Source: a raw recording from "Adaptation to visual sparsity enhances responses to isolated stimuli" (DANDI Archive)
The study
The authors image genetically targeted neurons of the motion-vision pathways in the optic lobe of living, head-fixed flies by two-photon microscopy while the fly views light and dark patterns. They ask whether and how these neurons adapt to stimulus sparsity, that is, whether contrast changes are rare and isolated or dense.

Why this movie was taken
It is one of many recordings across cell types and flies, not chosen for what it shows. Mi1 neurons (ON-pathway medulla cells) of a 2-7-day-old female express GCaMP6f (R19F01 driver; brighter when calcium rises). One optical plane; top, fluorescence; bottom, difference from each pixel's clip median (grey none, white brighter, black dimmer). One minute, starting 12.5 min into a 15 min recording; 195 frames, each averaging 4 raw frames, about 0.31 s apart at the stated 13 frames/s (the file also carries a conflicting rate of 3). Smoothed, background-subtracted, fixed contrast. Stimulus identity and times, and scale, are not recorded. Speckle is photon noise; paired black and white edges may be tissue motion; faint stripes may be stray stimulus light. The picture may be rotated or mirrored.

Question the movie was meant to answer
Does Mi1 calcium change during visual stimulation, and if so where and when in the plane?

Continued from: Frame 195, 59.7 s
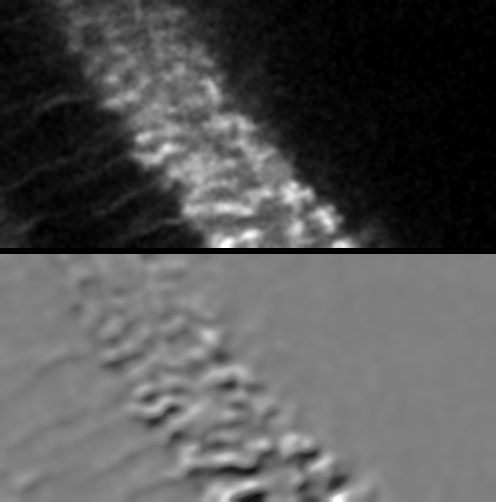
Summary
Mi1 neurons, one per medulla column, relay light increments to ON-motion cells. Known work shows that light relieves L1's glutamatergic inhibition (PMC6845231), so Mi1 depolarises and calcium enters, which GCaMP6f reports. Here the arbors held resting fluorescence throughout, with no sustained band-wide rise or fall. Arbors toward the brighter end dimmed briefly and repeatedly, by roughly 10-20%, at 1.2, 2.5, 4.6, 5.8, 8.6 and 10.8 s. Marginal arbors there brightened at 17-20 s, but the opposite end brightened with them and the tuft pattern altered, so that rise was probably a tilt.

Movement then dominated: the neuropil jumped toward its brighter end at 21.2 s, was pulled and released repeatedly with a peak at 34.5 s, deformed, and relaxed near its median position by 43.1 s. It then shifted the opposite way, with brief tugs at 48.3 and 51.1-51.4 s followed by recoil, and a slow pull at 57.5-59.1 s. Neurites and arbors moved together, so the brain probably shifted. Between the last tug and the slow pull, a dip of about 20% began in mid-band columns near 52 s, swept to the brighter end, and had recovered by 54.5 s: the best candidate for a calcium change.

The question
This movie answers only partly whether Mi1 calcium changes, and not at all whether light drives it. The strongest evidence is the dip at 52.0-54.5 s: one-signed, with a border roughly along the columns, about half a second later at the brighter end than in mid-band, while arbors at the dimmer end stayed near their median. The early dips at the brighter end are weaker candidates. In both, tufts kept their pattern and lost contrast only in step with brightness, which argues against focus or displacement; a passing shadow remains possible. In two other flies' Mi1 recordings from this dataset, columns brightened strongly and repeatedly, up to several-fold in one, whereas here the registered band varied by only a few percent outside the dips. At 21.5, 32.6 and 48.3 s, dark-light pairs on arbors and neurites show mainly displacement; at 43.1 s, near the median position, little change remains. Without stimulus times, neither visual responses nor adaptation can be judged.

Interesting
1. The dip at 52-54 s spared the dimmer end and travelled from mid-band toward the brighter end. A dark feature crossing visual space could do this. So could a retinal movement sweeping the columns' view across an edge, since fly retinas move and shift receptive fields (PMC10103069), and the dip followed a tug. Its evenness also suits a shadow in the light path. Confidence in calcium is low to moderate. Test: repeat with logged stimuli, a calcium-insensitive red marker, which a shadow would dim too, and mapped receptive fields.

2. The neuropil was tugged in the same direction at 48.3 and 51.1-51.4 s and recoiled within about a second, suggesting muscle contraction against elastic tissue. Movement is near certain, its source a guess. Test: film the proboscis, legs and retina during imaging, or immobilise candidate muscles.

3. The tissue also held a displaced position for many seconds (about 21-41 s, with interruptions). Around 17-20 and 35-38 s both ends of the band brightened together while tuft details changed, which suggests tilting in depth. Sustained posture or muscle tone could cause this, and rigid alignment would leave false signals. Confidence is moderate. Test: image volumes with a structural marker, and compare rigid with non-rigid registration.

